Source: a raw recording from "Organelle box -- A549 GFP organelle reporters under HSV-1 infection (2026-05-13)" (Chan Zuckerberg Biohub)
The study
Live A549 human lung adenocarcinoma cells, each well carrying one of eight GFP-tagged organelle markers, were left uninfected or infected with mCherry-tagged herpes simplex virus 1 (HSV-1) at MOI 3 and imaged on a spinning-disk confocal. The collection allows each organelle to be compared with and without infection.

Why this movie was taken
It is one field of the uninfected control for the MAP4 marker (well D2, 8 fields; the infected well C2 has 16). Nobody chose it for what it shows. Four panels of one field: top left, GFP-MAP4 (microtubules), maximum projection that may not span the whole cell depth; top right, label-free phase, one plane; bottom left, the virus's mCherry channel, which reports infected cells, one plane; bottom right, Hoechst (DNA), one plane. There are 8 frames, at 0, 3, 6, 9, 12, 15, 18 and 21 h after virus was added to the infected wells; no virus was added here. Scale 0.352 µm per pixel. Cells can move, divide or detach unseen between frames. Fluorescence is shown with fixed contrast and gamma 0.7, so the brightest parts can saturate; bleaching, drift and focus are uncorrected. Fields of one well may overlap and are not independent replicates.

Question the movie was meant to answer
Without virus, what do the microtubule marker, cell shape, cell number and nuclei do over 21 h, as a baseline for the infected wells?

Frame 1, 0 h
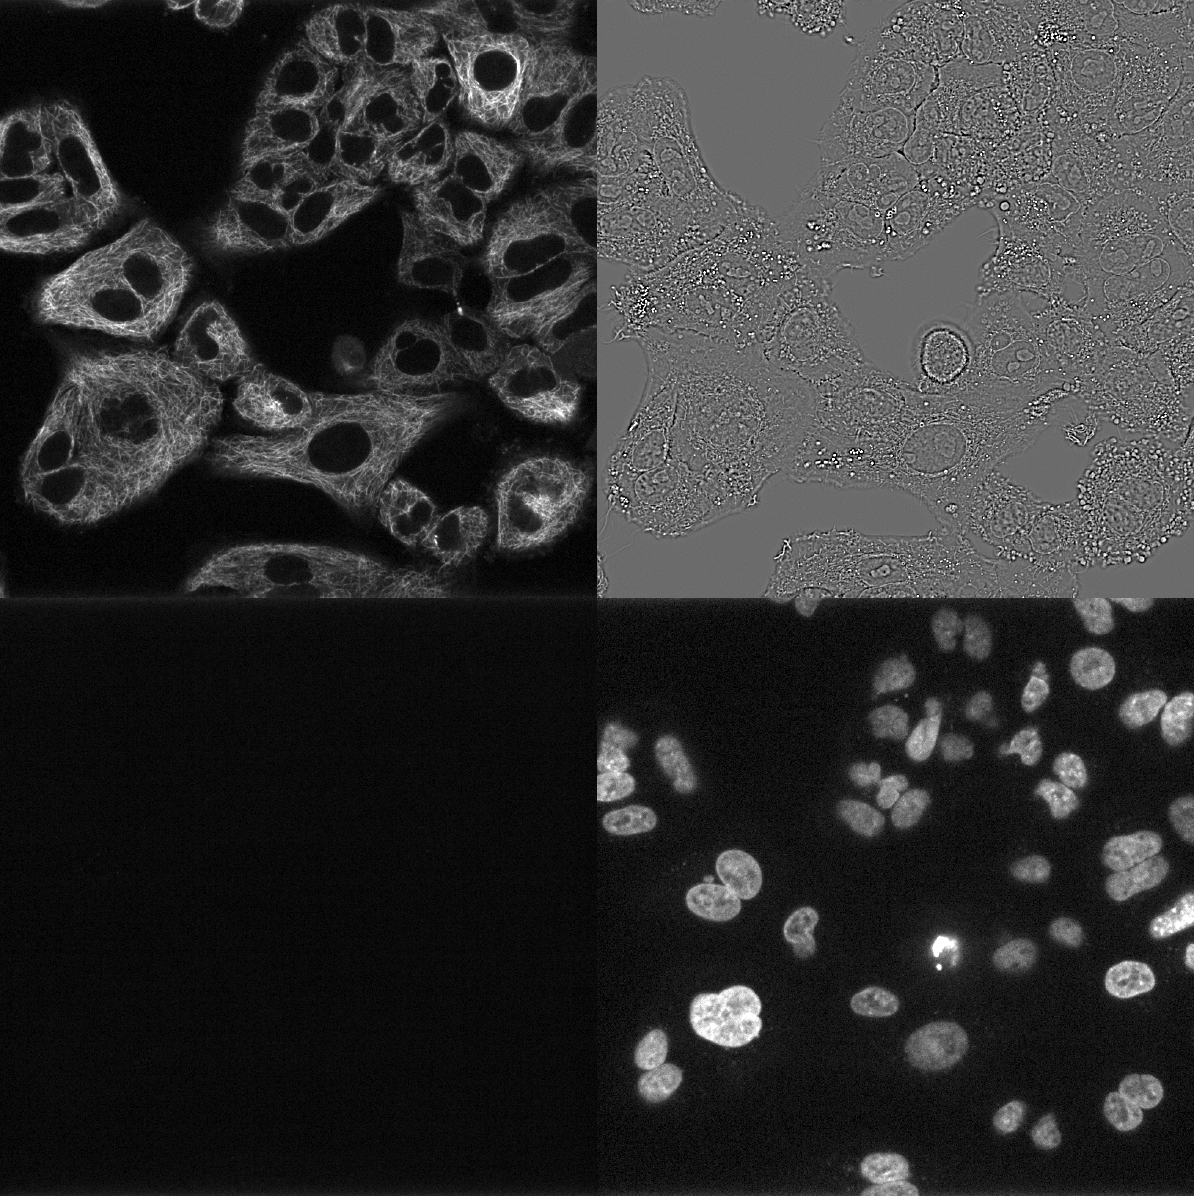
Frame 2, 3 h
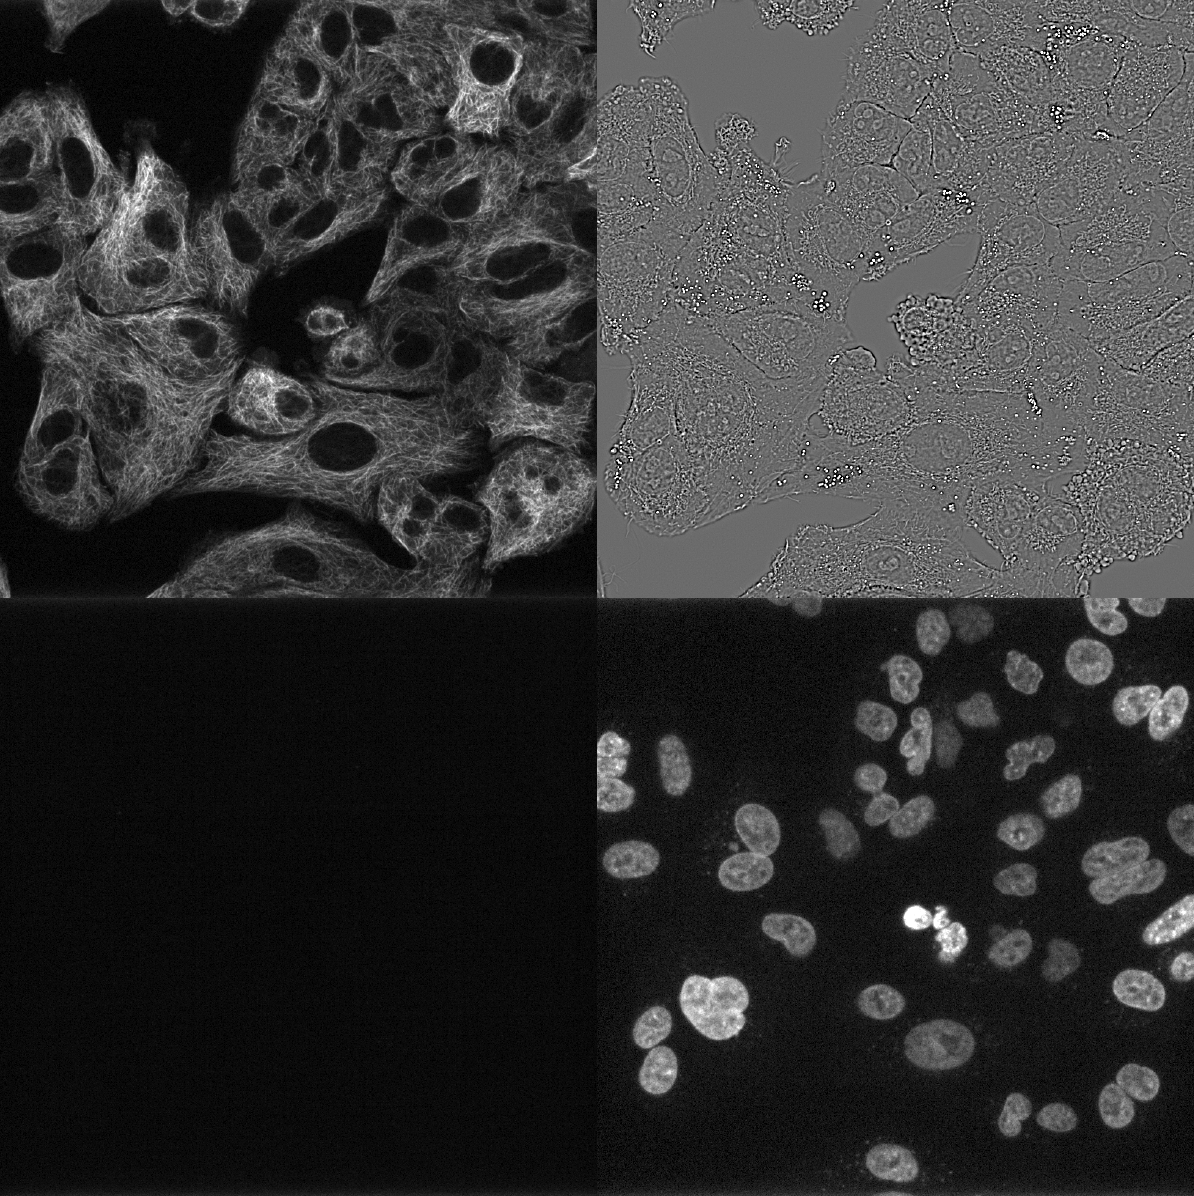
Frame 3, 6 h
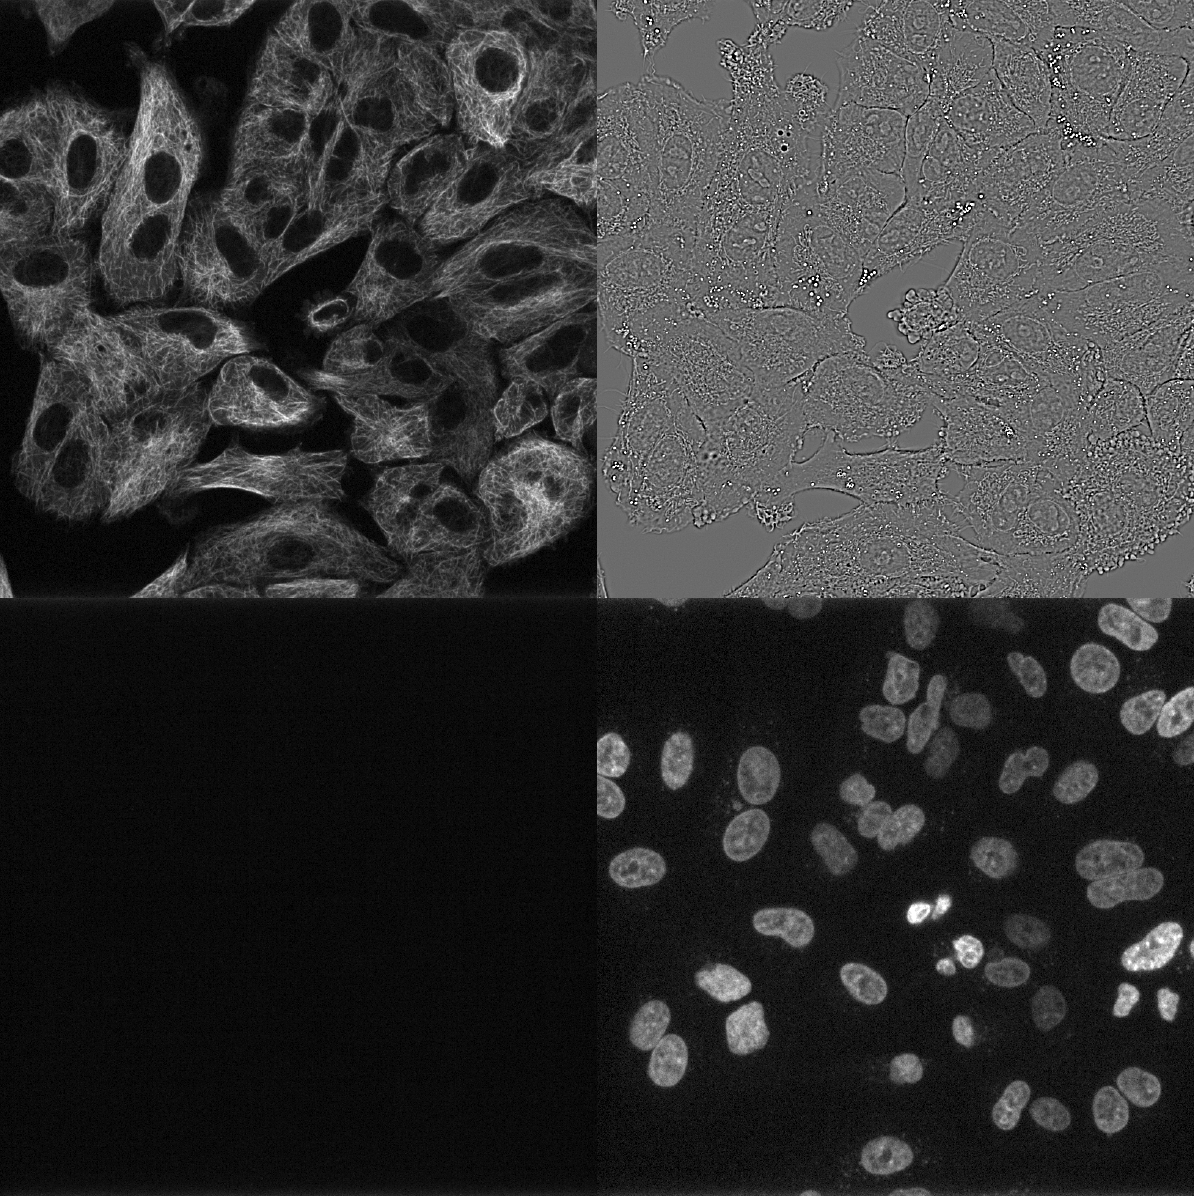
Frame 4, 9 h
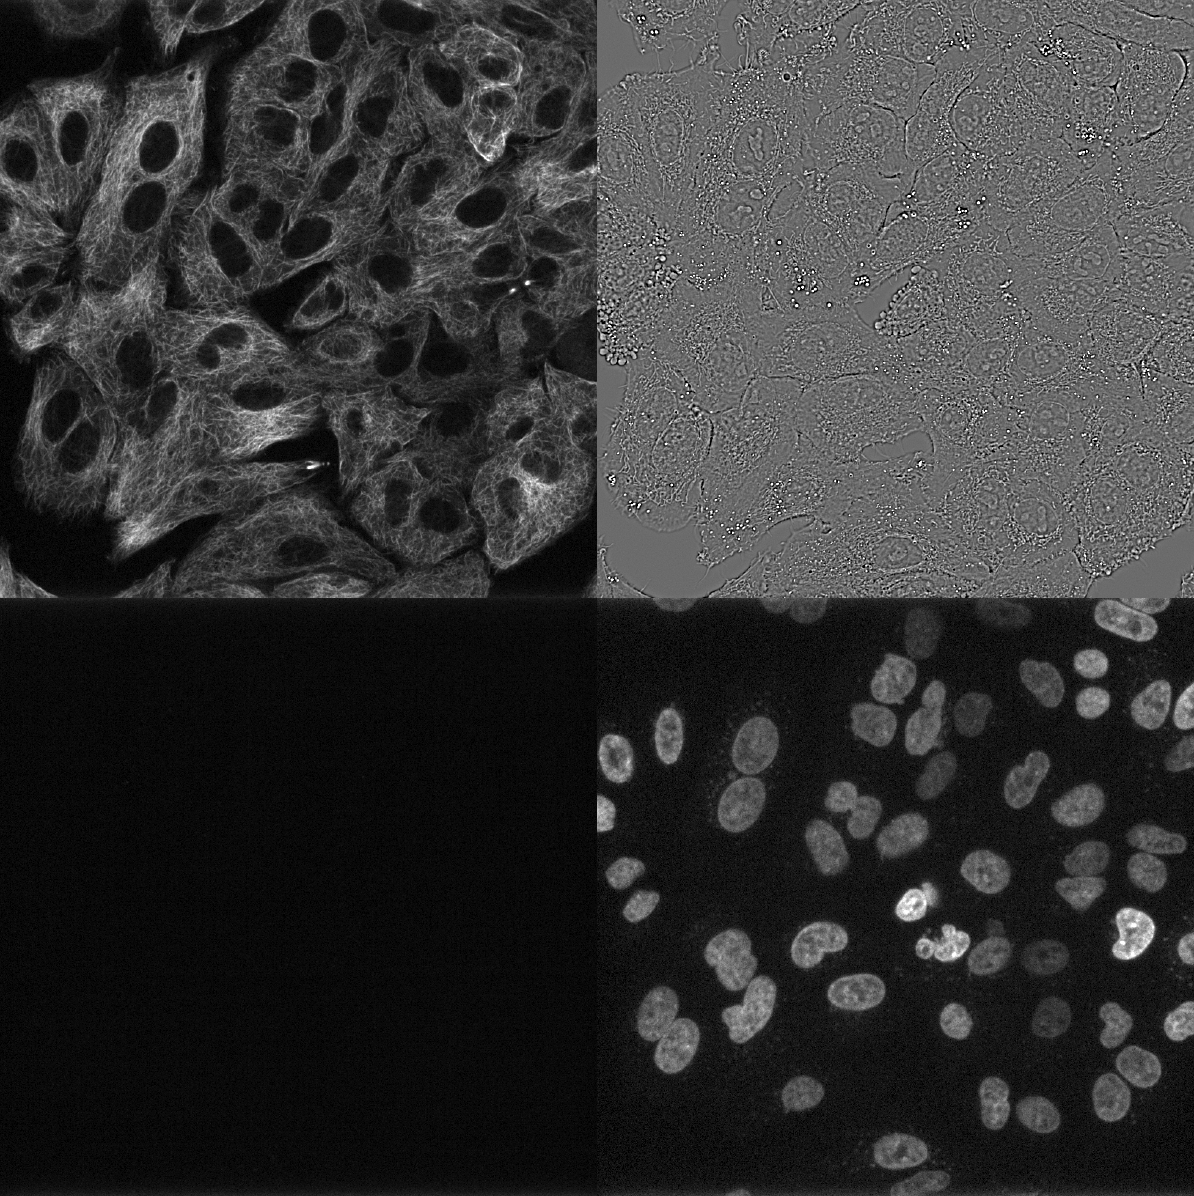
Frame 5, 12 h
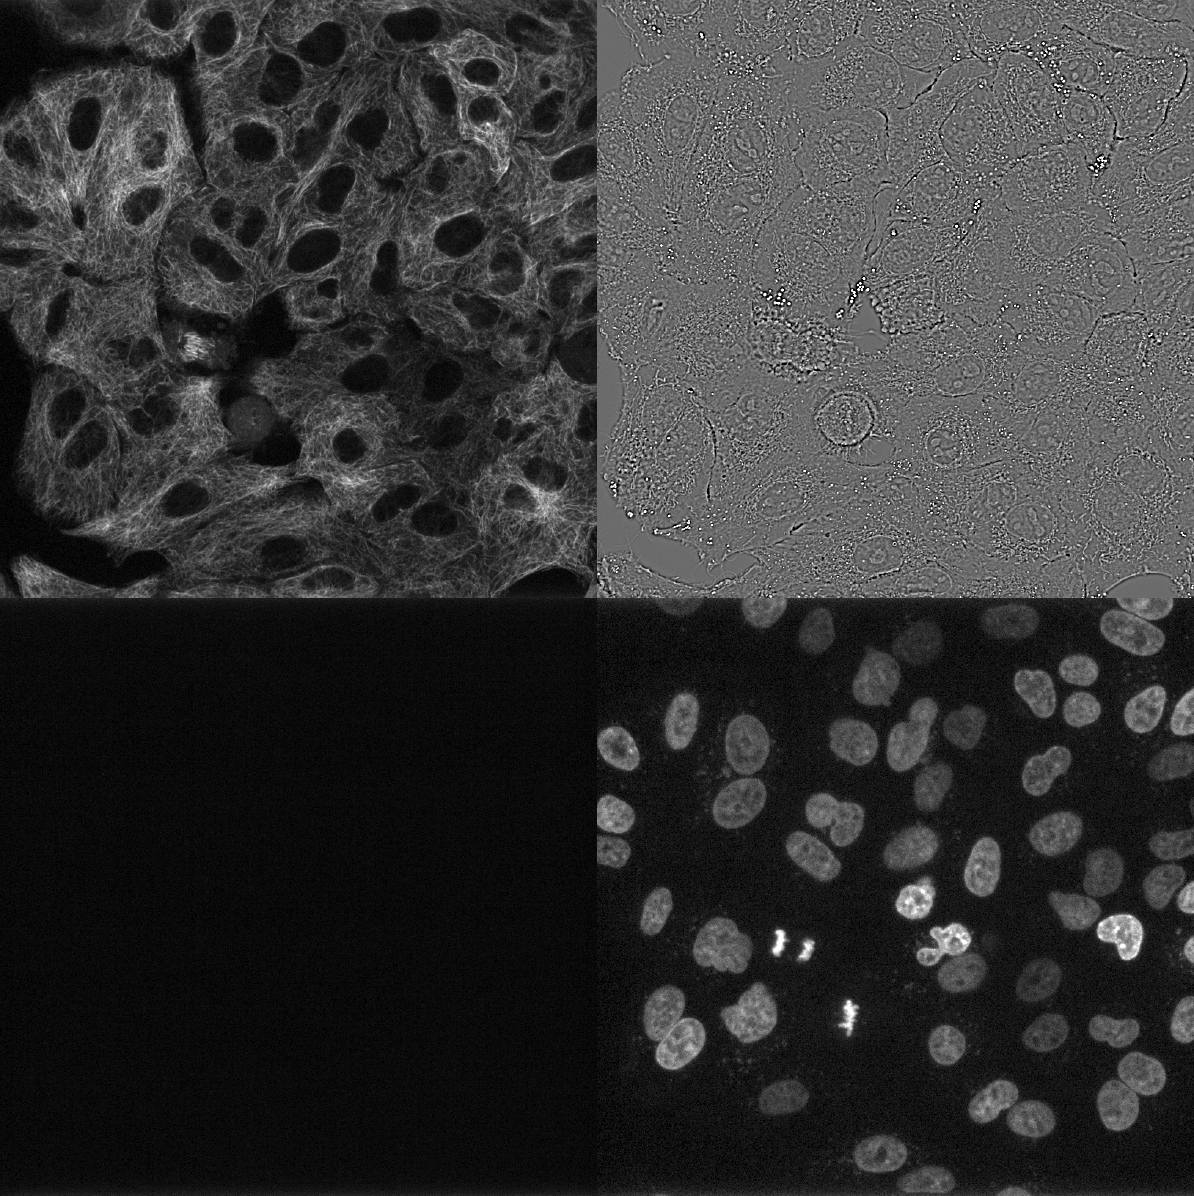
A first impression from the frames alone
A faulty division or aborted death leaves two long-lived cells with persistently bright, misshapen nuclei and prolonged blebbing. Seen: a rounded cell with clumped DNA and a separate fragment at 0 h is replaced at 3 h by two blebbing bodies with several unequal DNA masses. Two nuclei followed at the same place remain the brightest interphase-like nuclei to 21 h, changing among lobed, ring-like and capped shapes with small satellites, while MAP4 filaments return around them. One body is still blebbing at 12 h. Known: daughters normally stop blebbing and decondense soon after mitosis, as the daughters of the 12 h divisions here did within one interval. Inference: multipolar or missegregating mitosis followed by poor nuclear expansion fits. Partial recovery from an apoptotic episode (anastasis) or a neighbour engulfing debris could look similar. Long survival without virus also matters because bright, deformed nuclei could be mistaken for an infection effect.

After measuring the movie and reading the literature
Probable faulty division leaves two misshapen-nucleus survivors
In one event in an uninfected dish, a rounded cell with disordered DNA was replaced by two cells that were followed for 18 hours with lobed, unusually bright nuclei; one also kept a bubbling surface for about 9 hours, but several ordinary cells at open edges bubble for hours too.

A rounded cell at the edge of the central gap at 0 h resembles mitotic cells seen later in the field: smooth, phase-bright and full-sized, with a dim MAP4 disc. Its DNA does not: a broad crescent with a separate dot in place of a plate. At 3 h two blebbing bodies with several unequal DNA masses occupy the spot. Two nuclei can be followed from there to 21 h, both lobed, while MAP4 arrays form around them. The observation is confirmed, as one event sampled every 3 h.

Two of two followed nuclei stay at least twice as bright as the field median from 6 to 21 h; none of five daughters of ordinary divisions in the field does. Brightness alone does not mark abnormality, because a smooth, equally bright nucleus divided normally, and one of the lobed nuclei in another field faded to 1.4 times. Nucleus A is not always among the brightest. Its 'ring' excludes MAP4 and sits on a nucleolus-like spot, so it is probably a nucleolus.

Cell A's blebs last from 3 to 12 h, its companion's less. One normal anaphase cell is calm within 3 h, but another division stays rough for 3 h or more. A systematic search weakened the point: 18 other persistent phase hot spots occur in the four uninfected fields. Most are granules, but about three are blebby free edges lasting hours. A's blebbing stops when the gap closes, so the edge may explain much of its duration.

A faulty mitosis with two surviving cells is the best explanation, about 80%, but the division was not seen. No spindle was resolved, so 'multipolar' is a guess. 'Poor nuclear expansion' is untested: single-plane, partly saturated Hoechst cannot separate compaction, thickness, DNA content and dye retention. Aborted apoptosis (9%) fits the one-to-two change less well, and engulfed debris (4%) does not fit nuclei sitting in MAP4-dark holes.

Related lobed nuclei occur in all three other uninfected fields opened, including a binucleate cell that yields several nuclei and micronuclei; the full event repeats in none. Such nuclei therefore belong to this well's baseline. Two infected fields show a different, rim-like late pattern.

The record has no paper. The nearest published result is spontaneous multipolar mitosis with surviving daughters (PMC13325660); blebbing with trailing chromatids is known in flies (PMC5569077). What remains is one cell's long blebbing, with an ordinary alternative.

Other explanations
1. Aborted apoptosis (anastasis), about 9%. For: bright clumped DNA, blebbing, then recovery. Against: at 0 h the cell is full-sized and smooth; one cell becomes two; ordinary divisions here also bleb. No caspase readout. 
2. Debris engulfed by, or overlapping, normal nuclei, about 4%. Against: A and B each fill a MAP4-dark nuclear hole, clearest at 15-21 h, with nucleolus-like phase spots. 
3. Track swap, about 5%. Against: steps between frames are mostly under 35 px and the pair are distinctive; 3 h gaps prevent certainty. 
4. Free edge, not chromosome error, explains most of the bleb duration: about 50%, independent of rivals 1-3. For: A blebs while it borders the gap and stops as the gap closes by 15 h; B, further from it, settles sooner; about 3 of 18 other persistent hot spots are blebby free edges. Against: A blebs all round at 3-6 h. 
5. Light or dye stress as the cause of the faulty mitosis: untested; the record gives no dose, and the cell was already abnormal in the first frame. Compatible with the main explanation.

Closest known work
Nearest: PMC13325660 (opened at passages): spontaneous multipolar mitosis in about 1-2% of MCF10A divisions, with 99.4% of tripolar daughters surviving >24 h or to next mitosis. Same: surviving daughters of spontaneous abnormal mitosis. Differs: cell line; no blebbing or Hoechst brightness in the passages read. 
PMC5569077 (opened at passages): Drosophila neuroblasts with trailing chromatids show delayed nuclear envelope reassembly, prolonged cortical myosin and frequent blebs. Differs: fly cells, during division and not hours later. 
PMC13672370 (opened at passages): mitotic slippage gives deformed G1 nuclei. Differs: induced, one tetraploid cell, not two daughters. 
PMC6721694 (opened at passages): polyploid control cells of two cancer lines divide multipolarly and can survive; focus on heat stress. 
PMC2289843 (opened at passages): near-random segregation in multipolar cancer mitoses; survival left open. 
Abstracts only: PMC2851613 and PMC7502055 (micronuclei persist), PMC5655817 (anastasis). 
Left as new: only the single cell with hours of blebbing after a probable faulty division, which the free edge may explain.

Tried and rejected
DNA content from Hoechst: rejected, one plane, partly saturated, field median falling 0.27 to 0.14; a control mother's integral of about 800 is followed by daughters of about 130-190 each. The 0 h clump's integral (518 against 243-270 for two plates) falls to roughly 1.25x the 12 h plate when each is divided by its field's median, so it is not evidence of doubled DNA. 
Doughnut nucleus: rejected. Brightness as proof of abnormality: rejected. Phase roughness as a bleb detector: not specific, 18 other persistent hot spots. 
Display effects: the MAP4 projection cannot create the lobed nuclei, which are in single-plane Hoechst; the single plane can change apparent lobes, satellites and brightness, and saturation hides structure at 0-3 h. Fixed contrast with gamma was inverted before measuring. Three-hour sampling could hide intermediate events. 
Discarded numbers: merged masks at 3 h (A with B), 21 h (A with a neighbour) and for several comparators; discs that missed the nucleus (norm2 and R1 at 21 h, and probably D2_3 at 21 h); a mis-tracked 'non-dividing' comparator.

